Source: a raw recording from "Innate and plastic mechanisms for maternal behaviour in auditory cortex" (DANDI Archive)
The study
Mouse pups away from the nest emit ultrasonic distress calls, and virgin females can learn to retrieve them while co-housed with a mother and litter. The authors imaged calcium in excitatory or inhibitory auditory cortex neurons of female mice during tones, recorded pup calls and tempo-morphed calls, to ask how much call sensitivity is innate and how experience and oxytocin shape it.

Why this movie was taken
It is a baseline recording of a pup-naive virgin female (C57BL/6), before co-housing. Calls with changed intervals between syllables were played; sound times are not stored, so brightening cannot be tied to a particular call. In vivo two-photon imaging of a calcium indicator (name not recorded) in excitatory neurons; a cell brightens as calcium rises with firing. One grey panel, 232 frames about 0.26 s apart, 0 to 59.14 s, cut from raw frames 202-435 of 830. Running mean of 3 frames (0.8 s), light smoothing, fixed contrast, gamma 0.7, enlarged 1.5-fold. Brief events are blurred in time. Motion and bleaching are uncorrected, so shifts of the field can mimic brightness changes. Scale unknown; the picture may be rotated or mirrored.

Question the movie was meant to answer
Do excitatory neurons in a naive female's auditory cortex change in calcium while tempo-morphed pup calls are played, and if so which cells, when and how strongly?

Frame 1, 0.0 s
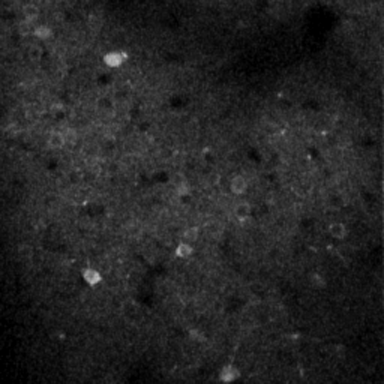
Excitatory neurons of a pup-naive female's auditory cortex lie here in a mesh of dendrites and axons, mostly quiet or at low calcium as far as one frame can tell. Thalamic and local cortical inputs drive such neurons; when they spike, calcium enters through voltage-gated channels and binds the indicator, which brightens and then fades over a second or so as calcium is pumped out. Auditory cortex generally fires sparsely, so a call may recruit only a few cells. The experiment asks whether calls with altered syllable timing engage these neurons before maternal experience.

Several somata appear as faint rings, because the indicator fills the cytoplasm but is largely kept out of the nucleus, as in healthy cells. The diffuse glow between them is neuropil, and the small dark gaps are probably unlabelled cells or small vessels, with a larger vessel likely shadowing the broad dark region. A few somata are much brighter, two with a process leaving the cell body. The brightest is filled throughout, with no dark nucleus, which suggests heavy expression or indicator in the nucleus as readily as sustained firing. Brightness alone cannot separate these; only a rise and decay in a cell, without its neighbours shifting, would indicate activity.

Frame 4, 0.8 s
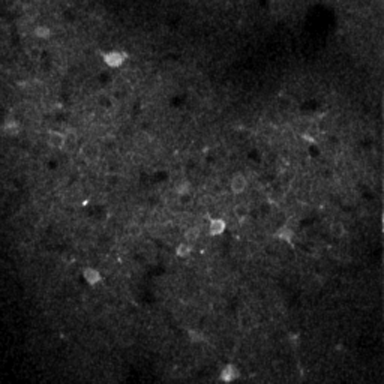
A group of excitatory neurons begins to fire almost together. A neuron near the centre, just above the bright cell there, goes from invisible to one of the brightest in view within 0.8 s, with a dark nucleus and a stub of dendrite. Over the same frames a star-shaped soma with short dendrites, a small elongated structure farther out and a strip of bright cytoplasm cut off by the edge of the field also emerge. Calcium entering during spiking would do this, and the shared onset points to common input, which could be a call or spontaneous.

The change is not uniform: the lower-left cell loses about a third of its signal, and a ring-shaped neuron and a faint soma on the far side fade. The unlabelled gaps keep their places and contrast, so a large shift of the plane is unlikely, although a slight focus change could help fine processes come and go. A spot on the left, probably a bouton or cut dendrite, flares too. The running mean makes even a sudden change look gradual.

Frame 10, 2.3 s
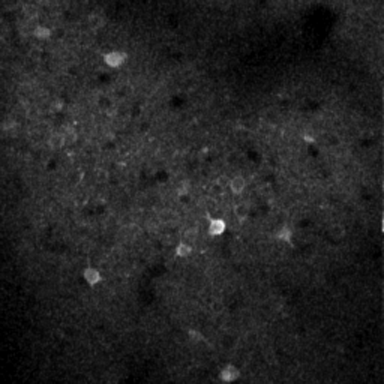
The central neuron did not lose calcium signal as a finished burst of spikes would predict; it brightened further, mostly between about 1.3 and 2.0 s, then levelled off. Its soma and dendrite stub stay in place, which fits renewed or continued spiking after a brief pause. The star-shaped cell and the elongated structure also hold their new level through 2.0 s, so the group that switched on together stays active together.

Other neurons do not follow. The lower-left neuron dims to about half its starting signal and shows a rim around a darker centre, as expected when calcium is low and indicator is kept out of the nucleus, and the upper-left neuron declines gently. The bright spot on the left fades within about a second of its flare, which would fit a brief calcium rise in a bouton or dendrite, though a process slipping out of focus could look the same. The dark gaps barely move, so depth drift is a weaker explanation than firing; whether the central cell decays while its neighbours keep their shape remains the test.

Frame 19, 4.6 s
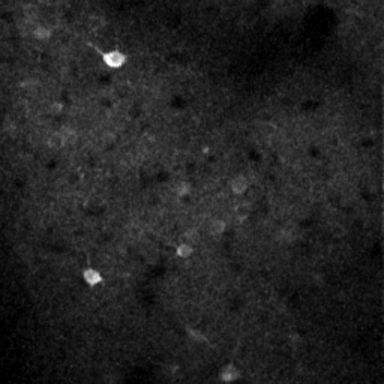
Several excitatory neurons now take turns showing calcium rises, most simply read as separate bursts of spiking. The central neuron dims steeply by about 3.1 s and is nearly lost in the neuropil by 4.6 s, while the lower-left cell triples its signal to a peak near 3.3 s, with dendrites lit above and below, and then declines. The small neuron between them peaks near 3.6 s, and a faint soma above the centre rises and fades sooner, around 3.1 s. The upper-left neuron stays low until 4.1 s, then brightens sharply with its dendrite.

Because neighbours change in opposite directions while the dark gaps hold position and contrast, firing explains these changes better than a depth shift; dendrites can emerge simply as their calcium rises. The star-shaped cell fades along with the central neuron, as if the input that drove both has ended. The staggered order of the others could reflect different call preferences or spontaneous activity; without sound times, neither can be chosen.

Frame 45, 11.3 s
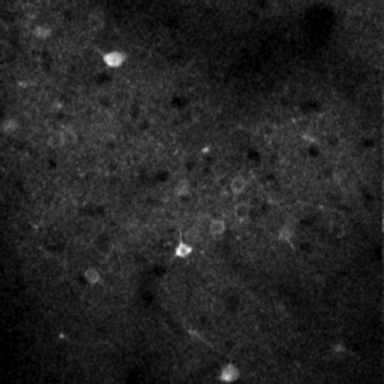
The same few excitatory neurons fire again, mostly in separate bursts, so activity stays sparse. The upper-left neuron peaks near 5.1 s, falls to a low around 8.7 s and peaks again by 9.7 s. The lower-left neuron does roughly the opposite: it dims, flares at 7.9 s with dendrites showing on both sides of its soma, then decays over two to three seconds to a faint ring. Such opposed changes at fixed positions are hard to explain by depth drift, and repeated rises in one cell strengthen the case for spiking.

The small neuron between the lower-left and central cells fades almost into the neuropil, then brightens steeply between 10.4 and 11.3 s. Its dendrite lights up while its nucleus stays dark, as expected when calcium rises in cytoplasm from which indicator is excluded at the nucleus. From about 11.0 s the central neuron, the star-shaped cell and the elongated structure also reappear together, roughly ten seconds after their first shared rise. A common input that repeats would do this, whether a sound or an internal rhythm; one repetition cannot tell which.

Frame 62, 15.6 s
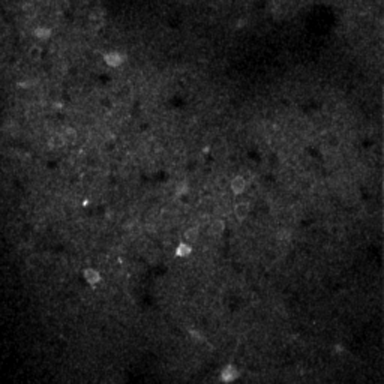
The small neuron between the lower-left and central cells keeps its calcium high for about two and a half seconds before clearing it, with two near-saturated peaks at about 12.0 and 13.8 s and a dip between them. That suggests two bursts in close succession rather than one brief burst. It then loses about half its signal by 15.6 s, and its upper dendrite fades from view by 14.8 s. The upper-left neuron declines steadily from the start, as if its firing has slowed. The lower-left cell rises to a modest peak at 13.8 s, falls back by 15.4 s and is turning up again at the end.

The central neuron brightens briefly at 13.3-13.6 s, and the star-shaped cell and elongated structure brighten with it, so this group again acts together, most simply through shared input. The dark gaps keep their outlines throughout, which favours firing over a depth shift. By 15.6 s the spot on the left flares at the same place as at 0.8 s, so it is probably an active bouton or dendrite, although a process re-entering focus cannot be excluded.

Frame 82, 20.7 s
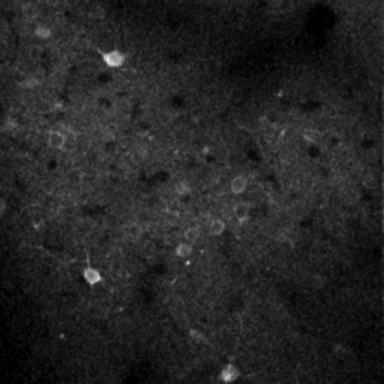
The small neuron spikes again, probably in a burst separate from the last. Its calcium falls through 17.7 s, jumps by 18.4 s with its upper dendrite lit, then decays over about two seconds. The upper-left neuron makes a small rise at 17.4 s, subsides, then flares at 20.0 s with its dendrite. The lower-left cell makes a small rise at 16.1 s, dims by 18.4 s, then steps up from 19.2 s and is still climbing at 20.7 s as two thin processes appear.

The upper-left and lower-left cells are therefore not reliably opposed, as the 11.3 s note might suggest. Their close onsets could reflect common input, perhaps a sound, or coincidence. The small neuron's simultaneous decline argues against a field-wide brightness change, and the dark gaps are unchanged, so the newly visible dendrites probably carry calcium themselves.

The left spot largely fades by 17.4 s and returns faintly near 18.7 s. At the very end the central neuron and the elongated structure begin to brighten, about ten seconds after their previous shared onset.

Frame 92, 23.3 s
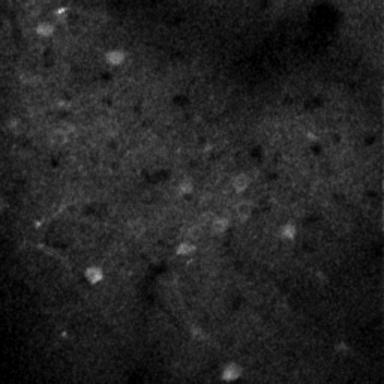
The central neuron fires again, and a group joins it. It brightens from 20.7 s, peaks around 22.0-22.5 s with a dendrite lit and its nucleus dark, then fades by 23.3 s. The star-shaped cell emerges from the neuropil with its branching processes, and the short elongated structure and the strip of cytoplasm at the field's edge brighten alongside it. These are the cells that rose together near 1 and 12 s. Nearby rings stay faint and the dark gaps keep their outlines during the rise, so common input repeating at about ten-second intervals explains it better than a new depth plane. Regularly delivered sounds could provide such input, but so could an internal rhythm.

The small neuron rises only modestly before dimming at 22.3 s. The upper-left neuron loses calcium signal gradually, while the lower-left cell stops climbing.

By 23.3 s the brain has begun to move: somata blur, dendrites vanish and the dark gaps shift slightly together. The last part of the dimming therefore cannot be read purely as calcium clearance, although the central neuron was already falling before the shift.

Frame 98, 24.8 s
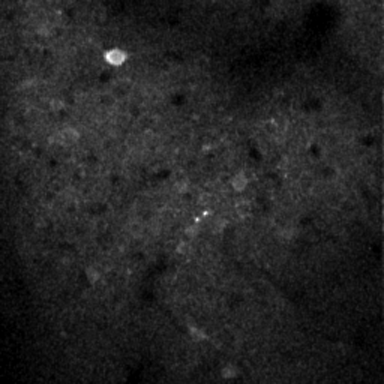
The brain moves in depth, and this probably accounts for most of the change. Well-separated neurons lose signal almost together: the lower-left cell, the small neuron, the corner cells and the bright soma at the lower edge dim mainly between 23.6 and 24.6 s, and the field slides sideways by a fraction of a cell body before partly returning. A shared drop in firing could contribute. However, dark gaps change outline, a faint ring emerges at left, and one ring-shaped neuron right of centre now looks filled, as if the plane cuts cytoplasm above or below its nucleus.

The upper-left neuron does the opposite, brightening from 23.6 s until it is the brightest cell in view, though still below its own peaks near 5 and 10 s, with a bright rim around a dimmer nucleus. A burst of spikes could do this, but so could the plane reaching the middle of its soma, which its sharper nucleus favours; both may add up.

Two bright spots near the small neuron appear by 24.6 s. They are probably cut processes entering the plane, though active dendrites or boutons are possible.

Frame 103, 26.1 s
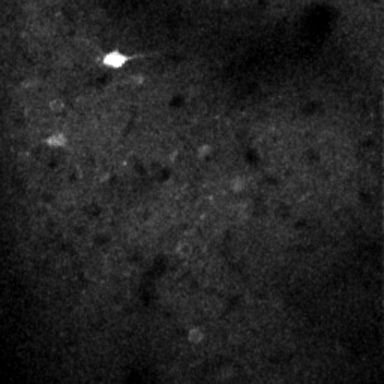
The upper-left neuron is probably in a strong burst of spiking while the plane keeps drifting in depth. Its soma climbs steadily to 25.6 s and stays saturated, hiding the nucleus, while most neighbours stay dim. Having continued to rise after its nucleus was sharply cut, it now looks more active than my last note allowed, though saturation hides any later peak or decay. Its dendrites do not simply follow calcium: one toward the corner shows first and then fades as the opposite one strengthens, as expected if the plane slides across the cell.

A neuron on the left appears abruptly at 25.1 s as a ring, brightens until about 25.6 s, then dims and loses its dark nucleus. It may have fired, but the ring beside it fades as it appears, so drift is at least as likely. The clearest sign of drift is a dark rod, probably a capillary segment, appearing by 25.9 s as new rings sharpen. The paired bright spots vanish by 25.6 s, which fits processes leaving the plane.

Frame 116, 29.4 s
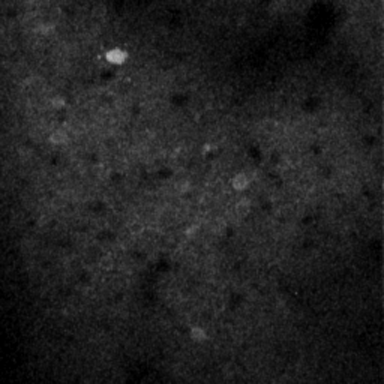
The upper-left neuron is probably winding down its burst, with calcium being pumped out faster than new spikes bring it in. Its soma stays near saturation until about 27.1 s, then dims gradually through 29.4 s, and no other cell shows a convincing new burst. The slow decline would fit tapering firing or clearance of a large calcium load, but the plane is also leaving its centre. Its dendrite is largely gone by 26.6-27.1 s, while the soma is still very bright, and the unsaturated cell body still shows no dark nucleus, so saturation alone may not have hidden it, as I said at 26.1 s.

The left neuron dims by 26.6 s, reappears as a ring around a dark nucleus at 27.1 s, then fades into neuropil by 28.4 s. Meanwhile the capillary-like rod disappears and the soma right of centre becomes a clearer ring by 28.9 s. These changes favour continuing depth drift over coordinated firing.

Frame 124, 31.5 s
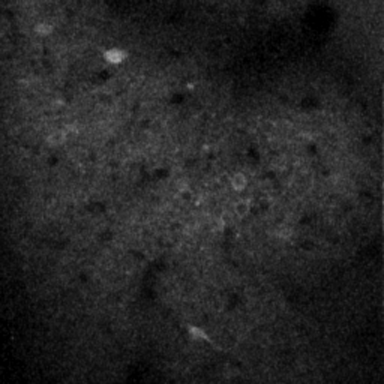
The plane moves in depth again, now back toward where it started, and no neuron shows a rise that can confidently be called a new burst. Right of centre, a second ring-shaped soma emerges just below the established one by 30.5 s, and both show clearer dark nuclei by 31.2 s, when the ring at left also sharpens. Such widespread sharpening while the somata stay dim fits the plane reaching nuclear level in several resting cells.

The neuron near the lower edge changes from a rounded soma to a tapered one, with a dendrite that starts to show at 30.2 s and lengthens through 31.2 s. Its modest brightening could include firing, but the shape change favours a new cut. The star-shaped cell, the central neuron and the elongated structure begin to brighten at 31.5 s, about ten seconds after their last shared onset, so firing may add to the plane's return there.

The upper-left neuron dims only slowly and still shows no dark nucleus. About four seconds after leaving near-saturation, that slow fall probably reflects some continued spiking or indicator inside the nucleus, rather than clearance after one brief burst.

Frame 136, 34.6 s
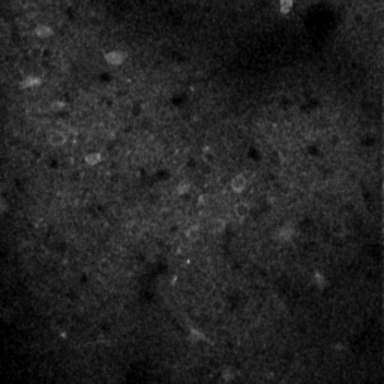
At least one quiet excitatory neuron probably fires a short burst here. A soma to the left, below the ring-shaped neuron, is lost in neuropil at 33.5 s, stands out with a bright rim around a dimmer centre by 34.1 s, then partly fades by 34.6 s. The nearby ring and upper-left neuron do not flare with it, so calcium entry and clearance in one cell is plausible, though a brief visit of the plane could look similar.

The star-shaped cell, the central neuron and the elongated structure stay moderately bright from about 31.7 to 34 s, and a soma between the centre and the right-hand rings peaks near 33.5 s. Their timing, about ten seconds after the last shared rise, suggests the same group firing again more weakly, but the plane is still settling back, so refocusing may contribute. A neuron near the left edge brightens between 33.0 and 33.5 s and stays bright, and one at the top border emerges over the last second; either could be active. Two bright spots, probably cut processes, flash at 34.1 s and weaken.

The upper-left neuron keeps dimming, as expected if its spiking is tapering. The lower-edge neuron and its dendrite fade early, giving no support for sustained firing there.

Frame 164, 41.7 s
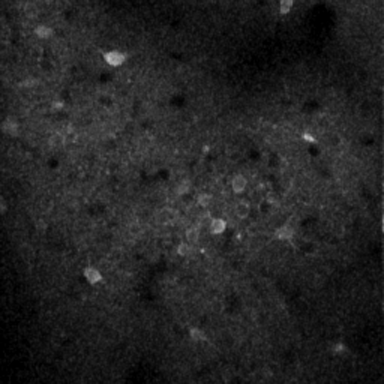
Excitatory neurons resume spiking in turn, with calcium rises more convincing than the ambiguous flashes of recent notes. The small neuron, recognised by its position and upper dendrite, is faint at 35.8 s, bright around a dark nucleus by 36.9 s, and near saturation at 37.9 s, then decays to a dim ring by 41.7 s. That fits a strong burst followed by calcium clearance. The upper-left neuron stays low until 38.1 s, flares by 38.7 s with its dendrite already lit, and peaks at 40.2 s before dimming: a new burst, not a continuation. The lower-left cell emerges faintly from 38.4 s and steps up by 40.7-41.0 s.

From 41.2 s the central neuron, the star-shaped cell with its dendrites, the elongated structure and the strip at the field's edge light up within half a second of one another, about ten seconds after their previous onset. Nearby small spots brighten too, but the dark gaps have kept their outlines since the plane settled, so shared input is likelier than refocusing. The left soma fades by 38.1 s, compatible with either clearance or a small drift.

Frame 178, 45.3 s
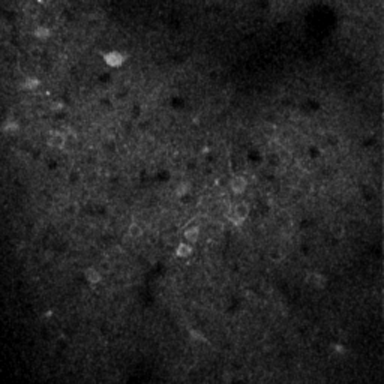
The upper-left neuron adds another burst of spikes to the one already under way, while other recently active cells clear calcium. Its dimming at 41.7 s was only a pause: it brightens at 42.2 s with a rim around a slightly darker nucleus, nears saturation with its dendrite at 42.8-43.0 s, then decays over about two seconds. That fast rise and slower fall, with the soma fixed in place, fits calcium entry during spiking followed by extrusion.

The central neuron, the star-shaped cell and the elongated structure fade by about 44.0 s, again together, as expected if their shared input has stopped; the lower-left cell dims over the same time. Short bright processes come and go around 43.5-44.0 s while the dark gaps stay unchanged, so they are probably active dendrites or axons, though a slight focus change is possible.

The small neuron and the ring-shaped cell touching it brighten together between 44.0 and 45.1 s, around dark nuclei, and curved processes nearby become visible by 45.3 s. Shared input to neighbours could recruit both. A neuron near the left edge emerges at 44.8 s with a thin dendrite, where a cell also brightened at 33.5 s.

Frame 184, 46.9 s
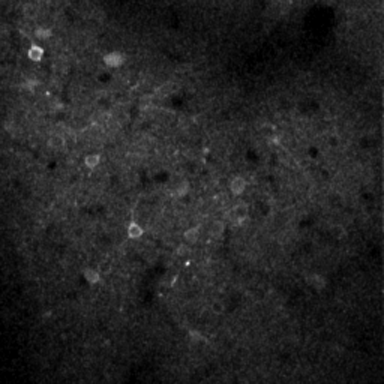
Several excitatory neurons not seen firing before now become active within about a second of each other. A ring-shaped neuron between the lower-left and small cells is barely visible at 45.3 s, bright by 45.8 s with its upper dendrite showing, and peaks at 46.1 s around a dark nucleus. It is a separate cell, because the lower-left neuron stays visible beside it as a dim soma. Near the upper-left neuron, another cell appears as a dim ring at 45.6 s and brightens steeply from 46.6 to 46.9 s around a nucleus that stays dark. The left soma below its ring-shaped neighbour rises from 46.3 s, as it did at 34.1 s.

Long wavy processes light up across the left half of the field at 45.6-46.3 s. The dark gaps hold their outlines, so a wave of calcium in dendrites or axons sharing the same input is plausible, although a slight focus change that reveals thin processes cannot be excluded.

The small neuron clears its modest rise and nearly vanishes by 46.1 s. The upper-left neuron loses its dendrites before its soma, dimming slowly.

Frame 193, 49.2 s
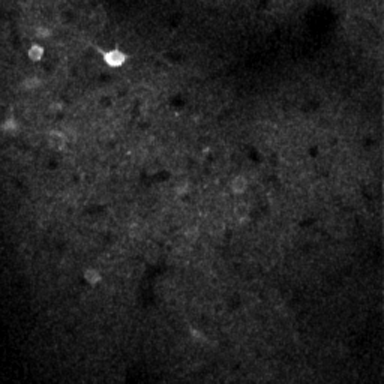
The upper-left neuron probably fires another strong burst. Its soma stays nearly level to 47.6 s, gains signal gently with one dendrite through 48.6 s, then jumps to saturation by 49.2 s as more dendrite stubs appear and most neighbours stay dim. Its earlier flares at this position favour spiking.

The ring-shaped cell near it fires in two bursts: it peaks at 47.1-47.4 s, dips at 47.9 s, and reaches a higher peak at 48.6 s with its dendrite lit before dimming. A dip and recovery in one cell, while the dark gaps keep their outlines, fits renewed calcium entry better than drift.

The other cells that joined at 46-47 s clear their calcium. The left soma fades into neuropil by about 48.1 s, and the ring-shaped neuron with the upper dendrite dims in steps to a faint ring by 49.2 s as the wavy processes disappear. The lower-left cell does the reverse, rising modestly to 48.4 s before it dims. A neuron emerging at the left edge from 48.6 s may also be firing, but its cell body is cut off by the edge.

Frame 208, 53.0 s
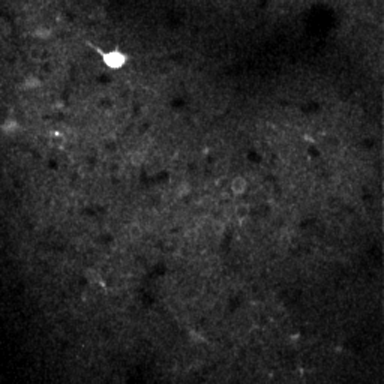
The upper-left neuron is probably sustaining its strongest spiking so far, with calcium entering about as fast as pumps remove it. Its soma saturates fully by 49.7 s and stays there through 53.0 s with its main dendrite lit, longer than its earlier flares. Saturation hides whether firing is steady or comes in repeated bursts.

Its ring-shaped neighbour does the opposite, fading over about two seconds until almost lost at 51.2 s. Its dark nucleus is clear at 49.7-50.4 s as the rim dims in place, which fits calcium clearance after spiking. It does not reappear, so the two cells do not share activity here.

By 52.2 s the central neuron, the star-shaped cell and the elongated structure show a small rise together, and the elongated structure is clearly brighter by 53.0 s, about the usual ten seconds or so after their previous onset. The lower-left soma nearly disappears by 53.0 s while a short process at its edge and a spot on the left ring appear; the dark gaps hold, so these may be active processes, or thin ones brought in by a slight focus change. An isolated spot that peaks at 50.4 s could likewise be an active bouton or dendrite.

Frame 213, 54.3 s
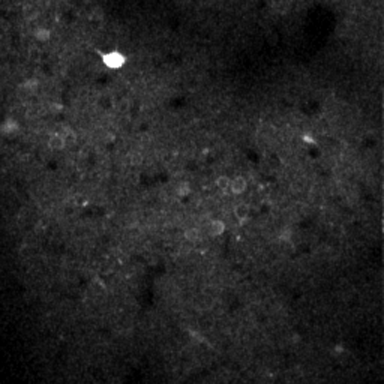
The recurring group of neurons fires again. The central neuron brightens from 53.8 s, mostly along one side of its soma, the elongated structure climbs to its brightest level so far by 54.3 s, and the star-shaped cell shows a weaker rise. These cells last rose together near 42 s, so this event comes at a similar interval to the earlier ones and again suggests shared, repeating input, whether a sound or an internal rhythm. Their different strengths from one event to the next are what variable responses would look like.

Around them, a second ring-shaped soma becomes distinct beside the established one by 54.0-54.3 s, and another faint soma appears next to the central neuron. The dark gaps do not change, so weak calcium rises in these neighbours are plausible, though a slight refocusing could also sharpen rings. The spot on the left ring fades as the rim becomes clearer, and the process beside the lower-left cell dims.

The upper-left neuron stays saturated, consistent with continued spiking, but its main dendrite shortens by 54.3 s. That could mean falling dendritic calcium, which the saturated soma would hide.

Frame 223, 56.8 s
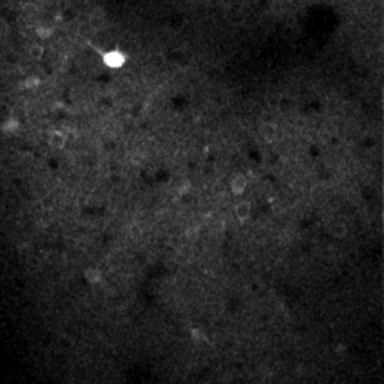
The upper-left neuron probably keeps spiking, but its calcium dips and recovers. Its saturated area shrinks from about 54.8 s to a minimum near 56.1-56.3 s, with darker patches inside the soma, then it is brighter again at 56.8 s with the main dendrite longer than before. A brief slowing of spikes followed by renewed calcium entry would do this, so the dendrite's shortening at 54.3 s did not signal the end of the burst. A neuron near the left edge and the left ring also brighten at 56.8 s; they could share input, or a small focus change could help.

Three other neurons rise briefly and nearly together. The ring near the upper-left corner that fired at 47-49 s is brightest at 55.6 s around a dark nucleus and then fades. The ring-shaped neuron with the upper dendrite, active at 46 s, returns weakly at the same moment. The lower-left soma emerges by 55.6 s, where only a short process was visible, peaks at about 55.8 s and is dim by 56.8 s. Since the dark gaps stay put, shared firing is likelier than a moving plane. The central neuron and the elongated structure meanwhile clear the calcium of their last event.

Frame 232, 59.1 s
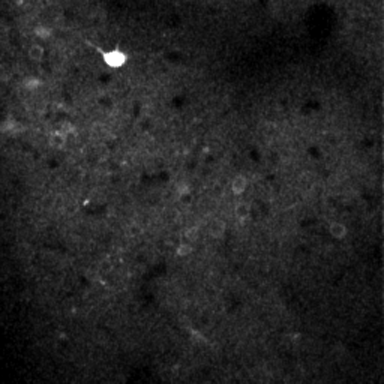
The upper-left neuron probably keeps spiking to the end of the movie. Its soma stays saturated, and by 59.1 s its main dendrite and a second stub stand out clearly. With only a slight dip near 56 s, it has been near saturation for over nine seconds, too long for one brief burst given its earlier two-second decays, though saturation still hides its firing pattern.

A few other cells change. A ring-shaped neuron toward the right edge, last clear in the first second, emerges from 57.9 s around a dark nucleus, and the small neuron makes a modest rise at 58.4-58.9 s before dimming slightly. The spot on the left flares again from 58.4 s. The lower-left soma fades into small fragments by 58.9 s. The dark gaps are stable, so weak firing is a reasonable reading of these rises, though a slight focus change may help thin processes appear.

Activity thus remains sparse in this naive female. Nothing here ties the upper-left neuron to the calls; the central, star-shaped and elongated group, which rose about every ten seconds, is the better candidate for a response to regularly repeated sound, but without sound times that stays a guess.

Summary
Thalamic and local cortical inputs drive these excitatory neurons. Spiking lets calcium in, which brightens the indicator, and pumps then clear it. The movie shows two patterns of sparse activity. The upper-left, lower-left and small neurons fire at their own times: upper-left near 5, 10, 20, 25, 40 and 43 s, lower-left near 3, 8 and 21 s, small near 12-14, 18 and 38 s. From 49.7 s upper-left stayed near saturation to the end. A second set, the central neuron, a star-shaped cell, a small elongated structure and a strip at the field's edge, rose together with onsets near 0.3, 11, 21, 31, 41 and 52-53 s, about every ten seconds. Further cells joined briefly at 45-48 s.

Large movement was confined to about 23-32 s, when the plane left in depth and came back; the pattern of dark gaps changed only then. Elsewhere the gaps were stable, so most rises there are better read as calcium, although thin processes could still be revealed by slight focus changes. The bright lower-edge soma faded in that shift and did not return.

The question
Partly, and with one good lead. Some excitatory neurons in this naive female change calcium. Whether calls cause it cannot be proven without sound times, but the group recurring every ten seconds is the best candidate. In another baseline recording from this mouse, also with tempo-morphed calls, the same cells brighten about every 10.2 s, as a response to regularly delivered sounds would. A rhythm from another source remains possible.

The strongest signals come from upper-left, lower-left and small, whose timing shows no clear ten-second pattern, so they may be spontaneous or selective. The ring near the upper-left corner, bright at 46.9-48.6 s and again weakly at 55.6 s, is another clear responder. Within the group the central neuron ranges from strong (2 s) to weak (33 s). Strength can be ranked only roughly, because saturation and smoothing distort amplitude. Tempo preference cannot be judged.

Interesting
1. The group rises about every ten seconds with the dark gaps unchanged, but with variable strength. If each event is a call set, the variation could reflect syllable tempo, adaptation or brain state. I am fairly confident of the rhythm, not its cause; aligning it to sound times and including silent blocks would test it.

2. The upper-left neuron stays near saturation for over nine seconds and usually lacks a clear dark nucleus. This could mean prolonged firing, or poor calcium handling. Neurons whose nuclei fill with GCaMP can show slower, wider calcium signals [PMC9699699], but the indicator here is not recorded. Unsaturated data, targeted electrical recording and repeat imaging would help.

3. The upper-left neuron rises at 24-26 s as the brain moves. Movement or arousal might drive that firing, or the plane may only reach its centre. Auditory cortex is on average suppressed during locomotion [PMC10499203], so excitation of this cell would be unusual. This is speculative; recording running, pupil size and depth would test it.

